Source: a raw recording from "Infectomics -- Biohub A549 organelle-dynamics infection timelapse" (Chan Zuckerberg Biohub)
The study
Live A549 human lung adenocarcinoma cells carrying a fluorescent organelle reporter and a viral-infection sensor were filmed on a combined label-free and light-sheet microscope, either uninfected or infected with dengue or Zika virus (MOI 5), to follow organelles over time.

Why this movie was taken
It is one of 12 uninfected control fields (no virus or vehicle added), filmed for comparison with infected wells. Top panel: fluorescence, green = SEC61B (endoplasmic reticulum), magenta = mCherry infection sensor. From general knowledge, not the record, such sensors are anchored in the endoplasmic reticulum and enter the nucleus once cut by the viral protease. Bottom panel: label-free phase of the same field, one plane. 50 frames, 30 min apart, from 4 to 28.5 h after the plate's other wells were infected (taking the archive's hours post perturbation as the first frame). 0.170 µm per pixel. Fluorescence is a projection that may not span the cells' whole depth, reduced in size, at gamma 0.7 and fixed contrast; the brightest parts can saturate. Bleaching, drift and focus are uncorrected. Fields of one well can overlap. The field was not chosen for what it shows and may be uneventful.

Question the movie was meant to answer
Without virus, how do the endoplasmic reticulum marker, the sensor's distribution, and the cells' shape, position and number behave over about a day?

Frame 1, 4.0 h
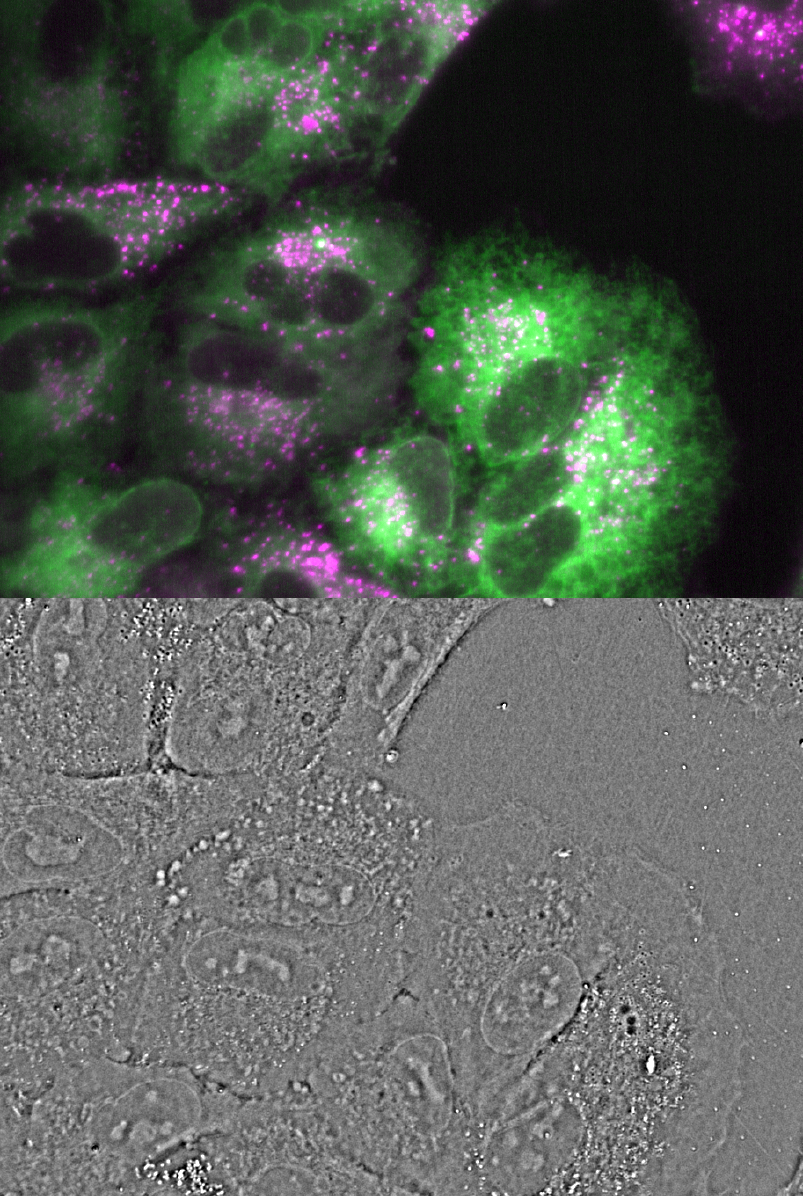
These A549 cells are lung epithelial cancer cells growing as a partly joined sheet beside open substrate, and they provide the virus-free baseline. SEC61B belongs to the translocon that passes new proteins into the endoplasmic reticulum (ER), so its reporter outlines that organelle. The ER is continuous with the nuclear envelope, dense around the nucleus where much protein is made, and drawn outward along microtubules into a peripheral network. The bright cells at the free edge show all three: a thin nuclear rim, a dense juxtanuclear mass and a lacy margin. In phase, their thin lamella extends past most of the ER toward the gap, suggesting they are spread and possibly poised to migrate.

The sensor should enter nuclei only after a viral protease cuts it. Here the nuclei lack strong mCherry signal, as expected without virus. The sensor's brightest signal is in puncta clustered beside nuclei, while a dimmer diffuse pool follows the ER, as an ER-anchored protein should. The puncta are probably lysosomes, where mCherry resists degradation and can outlast the protein it was fused to [PMC10085801], although aggregates are possible. SEC61B level differs greatly between neighbours, probably reflecting uneven reporter expression.

Visible nucleoli and intact nuclear outlines place the clear cells in interphase. One upper cell has several rounded compartments excluding SEC61B, perhaps a lobed nucleus. The coming day tests how much all this varies through migration, division and ordinary turnover.

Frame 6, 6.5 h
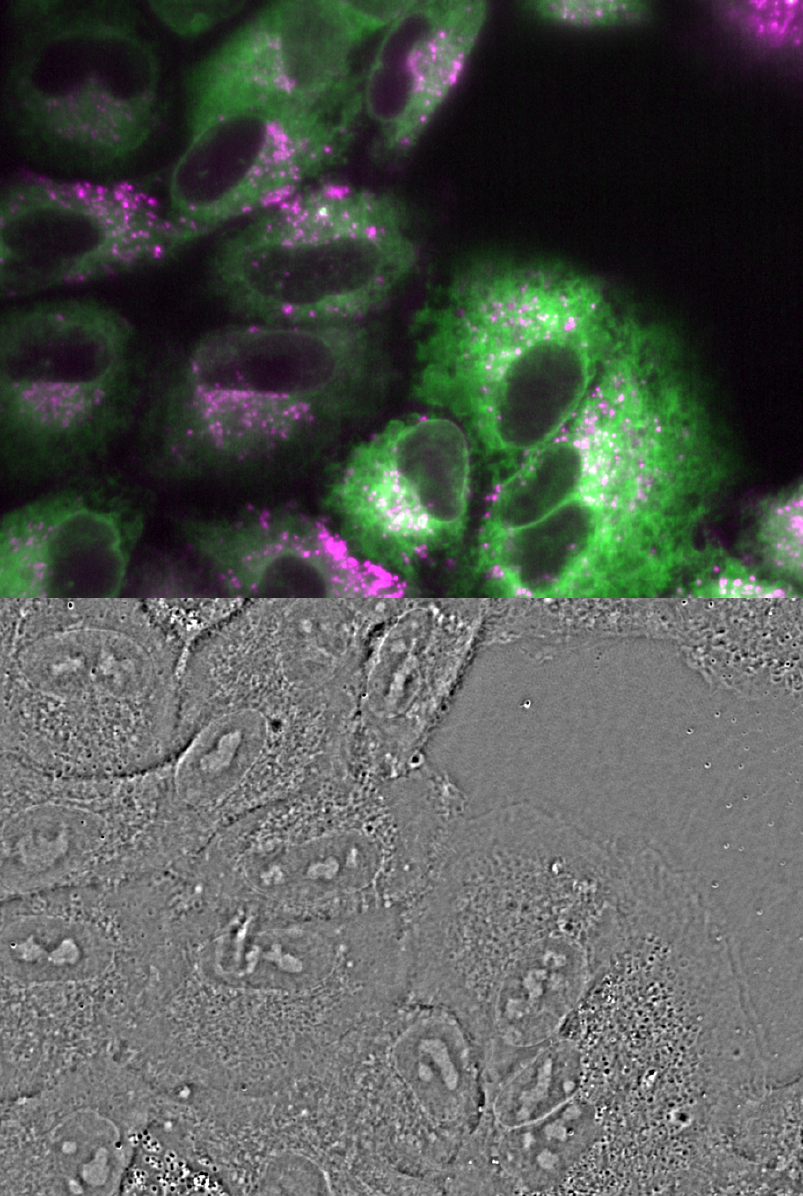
Over these 2.5 h the uninfected cells shift against one another and the open gap narrows, as expected of motile, loosely joined A549 cells. Thin lamella, probably driven by actin assembly, now spans the gap's upper border, and two SEC61B-positive cells have entered along the upper and lower-right margins. The lower-left nucleus has moved away from the gap, while the bright edge group stays almost in place.

That group's lacy peripheral ER has blurred, but phase still shows its lamella, so a higher optical section explains this better than ER retraction. The same may apply to the central nucleus: it looked paired, but now reads as one oval, matching its earlier phase outline. The upper cell's rounded compartments are no longer distinct, which weakens the lobed-nucleus reading.

The sensor remains in mobile puncta, many forming one-sided caps beside nuclei, as lysosomes gathered near the microtubule-organizing centre would. Nuclei show no strong mCherry gain. By 6.5 h a cell mostly outside the upper field edge has drawn its border into a sharp, phase-dark line, which may be the start of mitotic rounding; no completed division and no death is evident.

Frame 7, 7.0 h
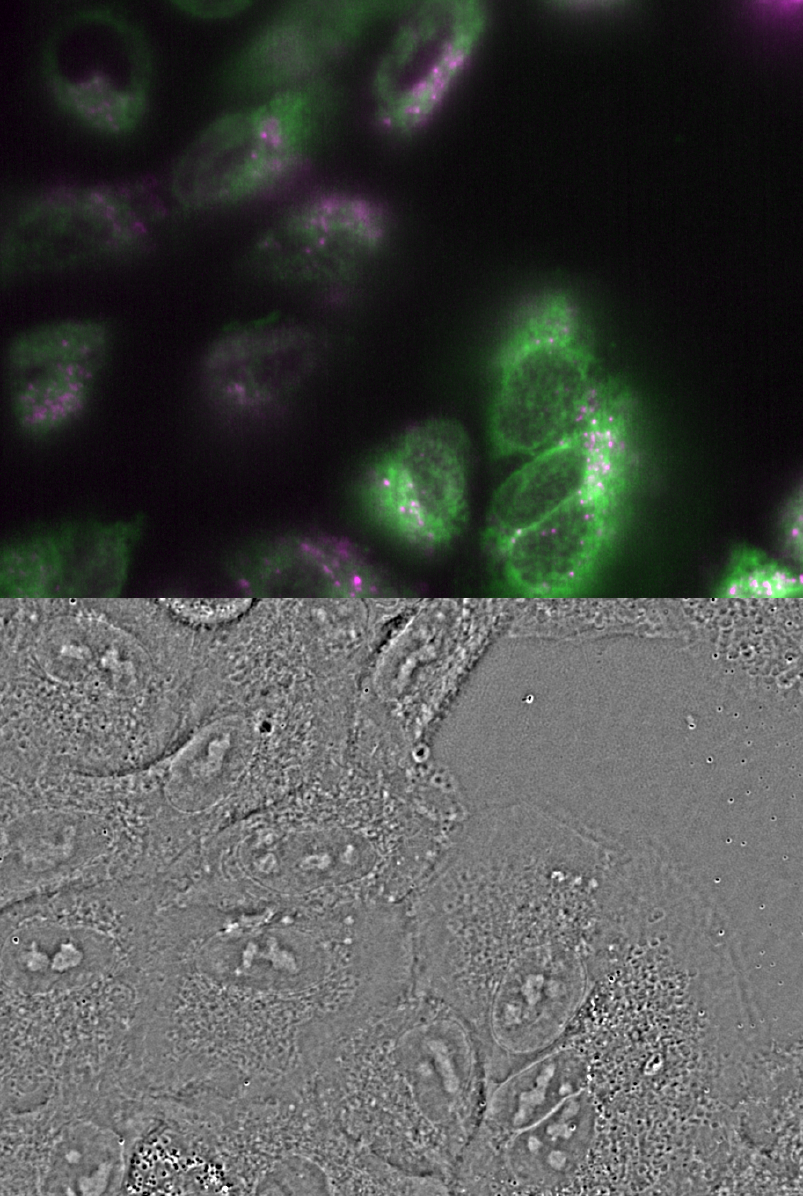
The uninfected cells probably kept their ER in place over this half hour. SEC61B seems to have shrunk to compact islands around the nuclei, yet phase shows the same spread bodies, lamellae, nucleoli and gap, so the fluorescence has most likely moved to a higher section rather than the ER having collapsed.

That section shows the cells' height. The thin margins drop out and the nuclear domes remain, as expected of flat epithelial cells that are thickest over the nucleus. In the bright edge group, nuclei that were dark ovals now carry mottled SEC61B, probably ER and outer nuclear envelope on the nuclear roof, not protein entering the nucleus. The upper-left cell still shows a dark nuclear interior inside an ER ring, so it may stand taller.

The one cell that does change shape lies at the upper field edge. Only its lower rim is in view, but it is now smoothly rounded and refractile, so it may be in mitosis.

Fewer sensor puncta are visible, probably because most lie lower, beside the nuclei. A few overlie the lowest edge nucleus, but no nucleus fills with mCherry, so there is no sign of sensor cleavage.

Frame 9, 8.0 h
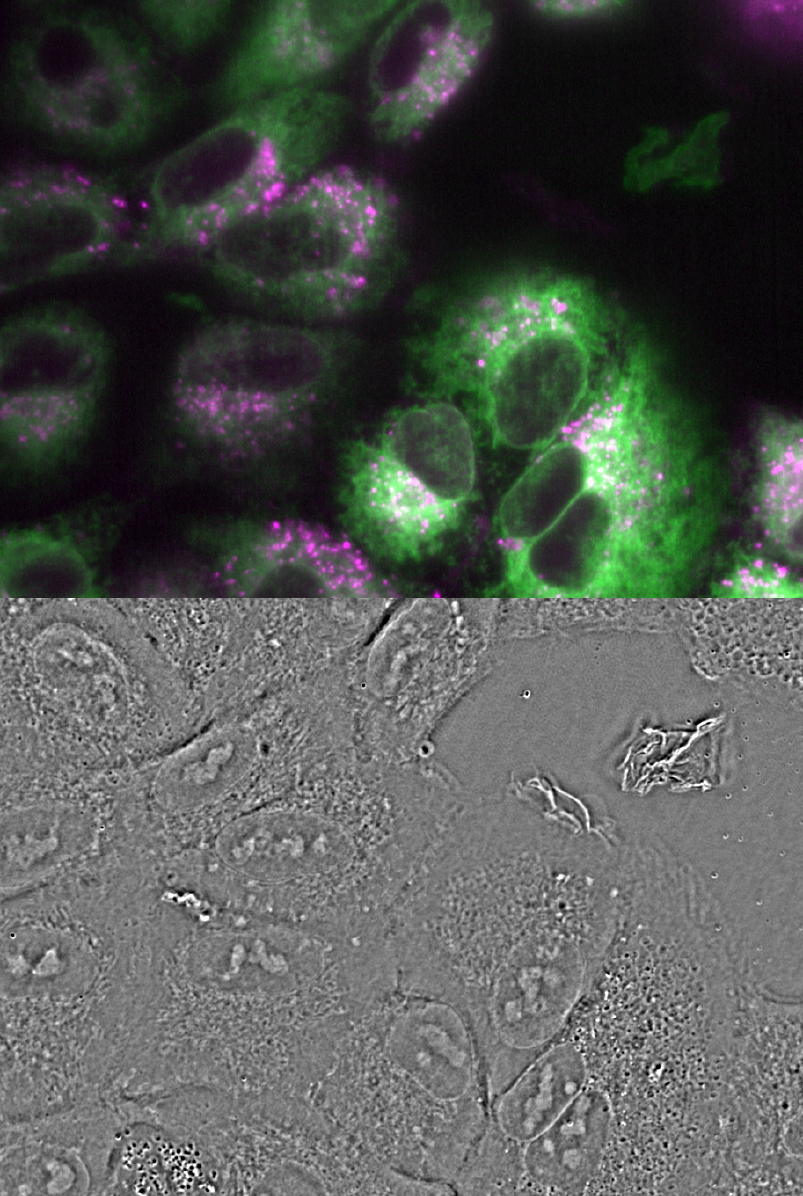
These uninfected cells kept a spread ER throughout, and its return here without any remodelling supports the earlier focus explanation. As the section descends, SEC61B again resolves nuclear rims, juxtanuclear masses and outlying ER, while the phase outlines of the bodies change little.

In the edge group, two tightly apposed nuclei clear inside by 7.5 h, whereas the nucleus above them stays mottled, probably because nuclear heights differ. A single SEC61B line separates the pair, both nuclei border one ER mass, and I see no cytoplasm between them. They may belong to one binucleate cell, though two closely pressed cells remain possible.

Sensor puncta reappear as juxtanuclear clusters and arcs, most likely through focus rather than new synthesis, and no nucleus fills with mCherry. At the gap, the lower-right cell seems to advance. Crumpled sheets lie at cell edges by 7.5 h and within the gap by 8.0 h; one gives signal in the SEC61B channel, so it may be shed membrane or autofluorescent debris.

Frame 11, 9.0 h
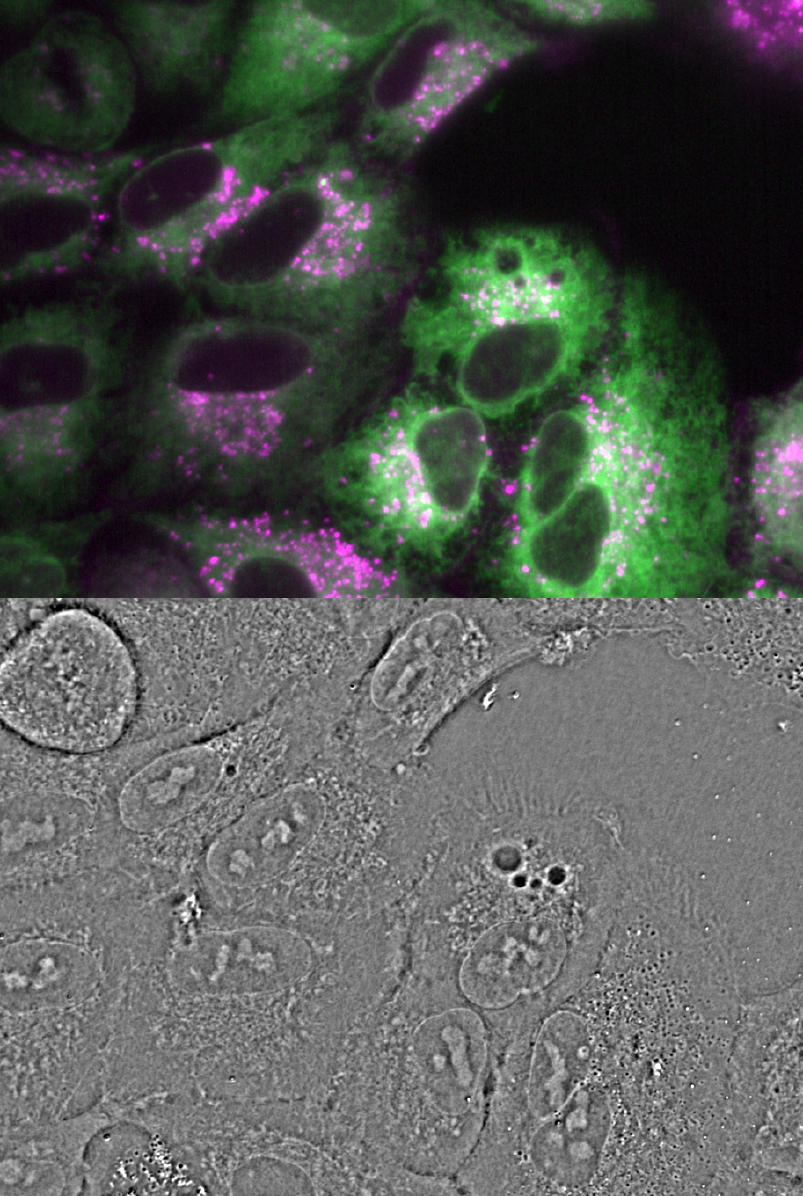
The upper-left cell has entered mitosis, the first division event in this baseline. At 8.0 h it was a spread interphase cell with visible nucleoli; by 9.0 h phase shows a sharply bounded, rounded body with neither nucleoli nor a nuclear outline. SEC61B surrounds a narrow dark bar, probably chromosomes aligned in a metaphase plate seen edge-on. In other cells, Cdk1 drives nuclear envelope breakdown while actomyosin tension and osmotic swelling round the cell, and the ER is pushed outward, clear of the chromosomes. The change is rapid, mostly after 8.5 h.

The upper cell of the bright edge group forms round vacuoles by 8.5 h, and one is larger by 9.0 h. They exclude SEC61B and have phase contrast opposite to the dense nucleoli, so they are probably fluid-filled macropinosomes rather than lipid droplets.

The apposed nuclei move but still share one ER mass, supporting a binucleate cell. Sensor puncta stay juxtanuclear and interphase nuclei stay dark, so neither event has triggered sensor entry.

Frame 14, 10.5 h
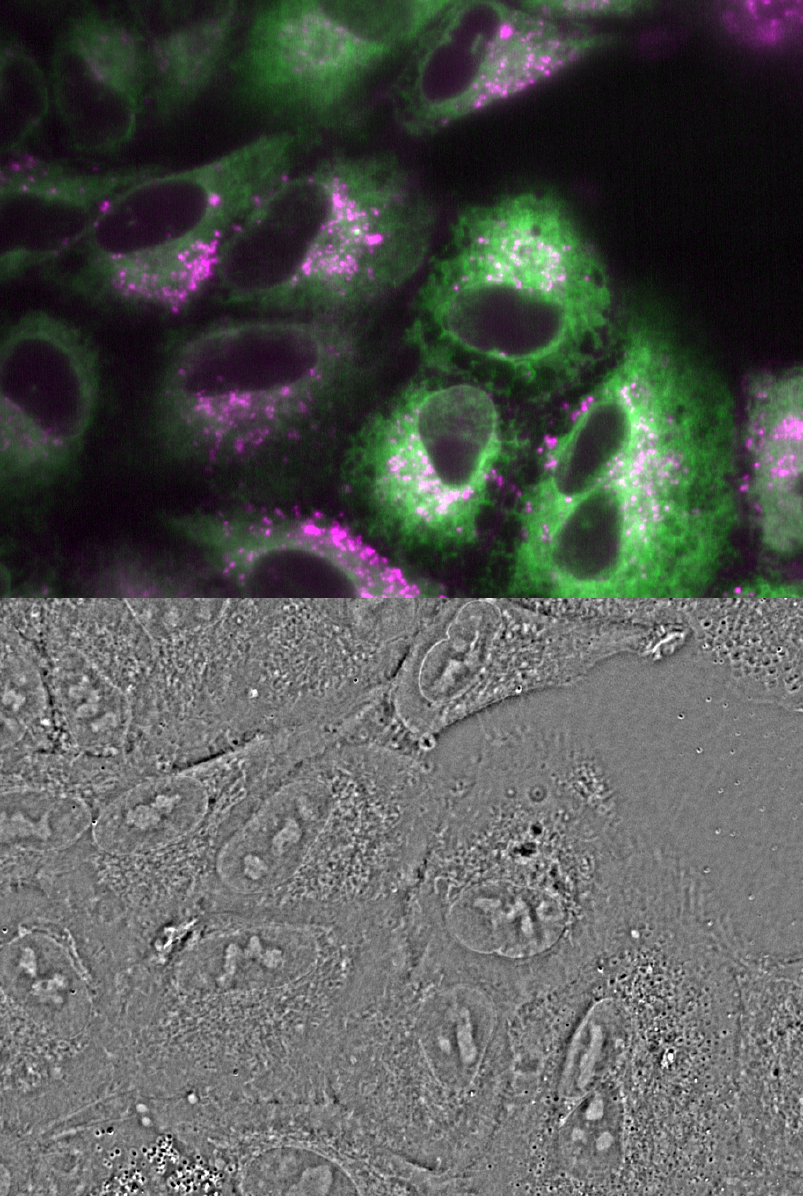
The upper-left cell has finished dividing, adding one cell to this baseline. Anaphase and cytokinesis fall within the half hour after 9.0 h: by 9.5 h two rounded daughters lie side by side, each with its own dark chromatin mass in surrounding SEC61B. In other cells, ER membrane wraps the chromosomes in late anaphase to rebuild the nuclear envelope. Here SEC61B encircles a broader dark nucleus by 10.0 h, and by 10.5 h both daughters have flattened and show nucleoli, so re-entry into interphase is slower than the split. Neither daughter nucleus fills with mCherry, so breaking and rebuilding the envelope did not mimic infection.

The edge cell's vacuoles shrink steadily and nearly vanish by 10.5 h, supporting macropinosomes, which lose fluid and fuse with lysosomes as they mature. That cell's nucleus also rotates. Its lower-left neighbour's nucleus shows SEC61B over only one end, probably because the nucleus is tilted through the optical section. The apposed nuclei slide until they meet mainly end to end, still beside shared ER.

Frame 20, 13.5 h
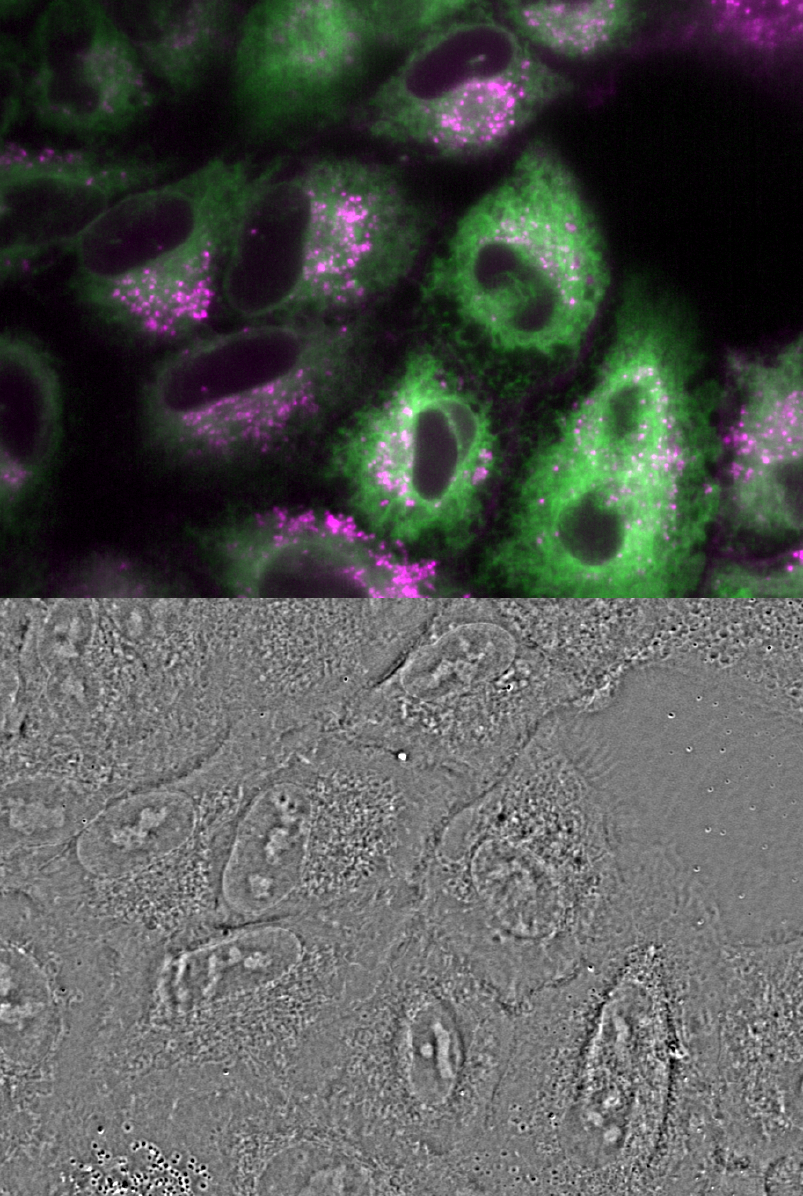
The uninfected cells keep reworking the gap's edge but narrow it only slightly, the open area in view falling from about 1,070 to 910 µm². Thin crumpled folds recur along its border, spread widely at 11.5 h and mostly vanish by 13.0 h, which makes membrane ruffles likelier than debris for these folds. They carry little SEC61B, as actin-filled ruffles should, so the isolated SEC61B-positive sheet seen in the gap at 8.0 h is a different thing and may still have been shed membrane. The upper bright edge cell forms another large SEC61B-free vacuole at 11.0 h, which shrinks by 12.0 h; ruffles that fold back and trap fluid would make such macropinosomes. The cell above it shortens its trailing or leading process and rounds up its outline by 13.0 h, while its nucleus turns.

The upper edge nucleus rotates too, and SEC61B briefly cuts across it at 12.5 h and again at 13.5 h, probably from envelope dents or a higher optical section. In its lower-left neighbour, a rim-bounded SEC61B crescent persists beside the dark nucleus, so a folded envelope or ER sheet now fits better than simple tilt. The paired nuclei remain within one ER mass. Sensor puncta stay juxtanuclear, and nuclei do not fill with mCherry.

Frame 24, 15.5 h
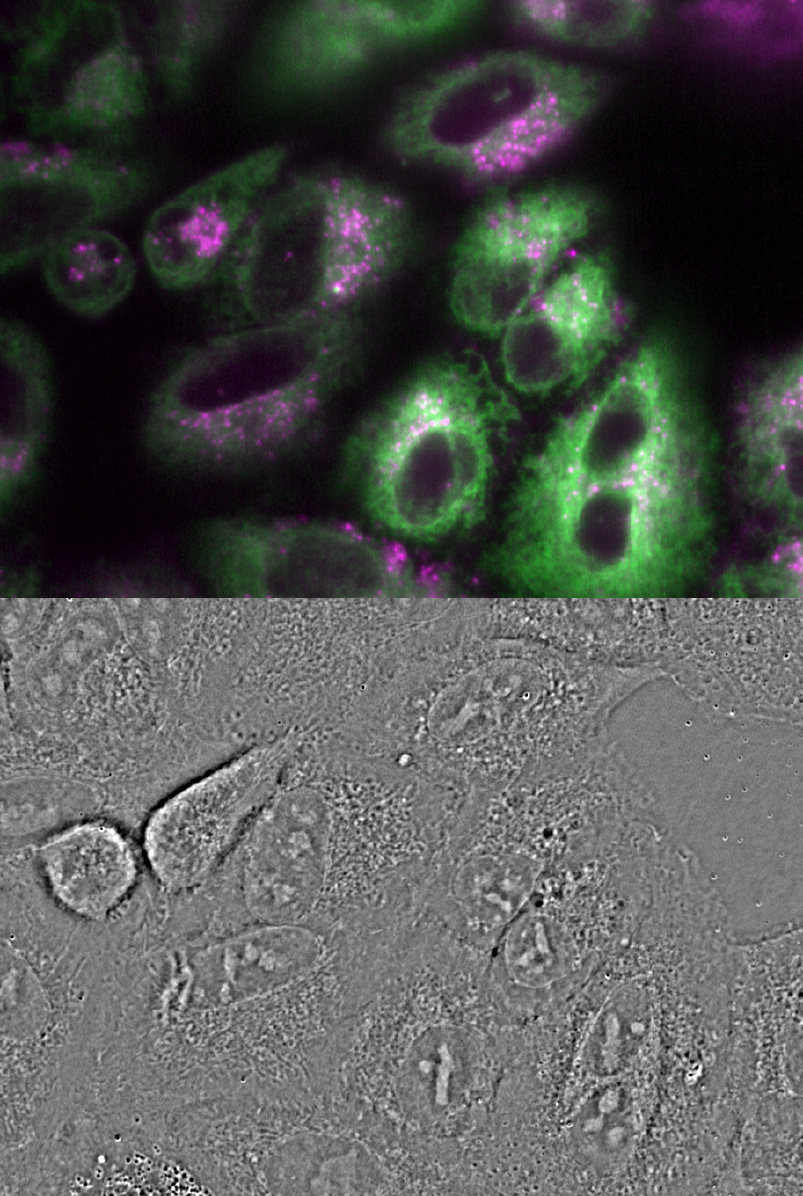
Two more uninfected cells enter mitosis, so normal cycling keeps adding cells. The upper edge cell has rounded up by 14.0 h, with SEC61B forming a thick ring around a dark centre that is probably the chromosomes. By 14.5 h it is two daughters, each with an SEC61B-rimmed nucleus, and by 15.5 h both have flattened and show nucleoli. At 13.5 h its nucleus was already mottled and lacked distinct nucleoli, so the SEC61B cutting across it then was probably a prophase envelope indentation, rather than the passing dent or focus effect I suggested.

A cell left of centre contracts abruptly between 14.5 and 15.0 h, leaving a tapered tail, and is two compact bodies by 15.5 h. This is most likely cytokinesis, pending respreading, since neither shows a clear nucleus yet.

Sensor puncta are inherited by both daughters of each pair; the edge pair's nuclei do not fill with mCherry. The neighbouring interphase cell keeps its SEC61B-bounded crescent, supporting a lasting envelope fold.

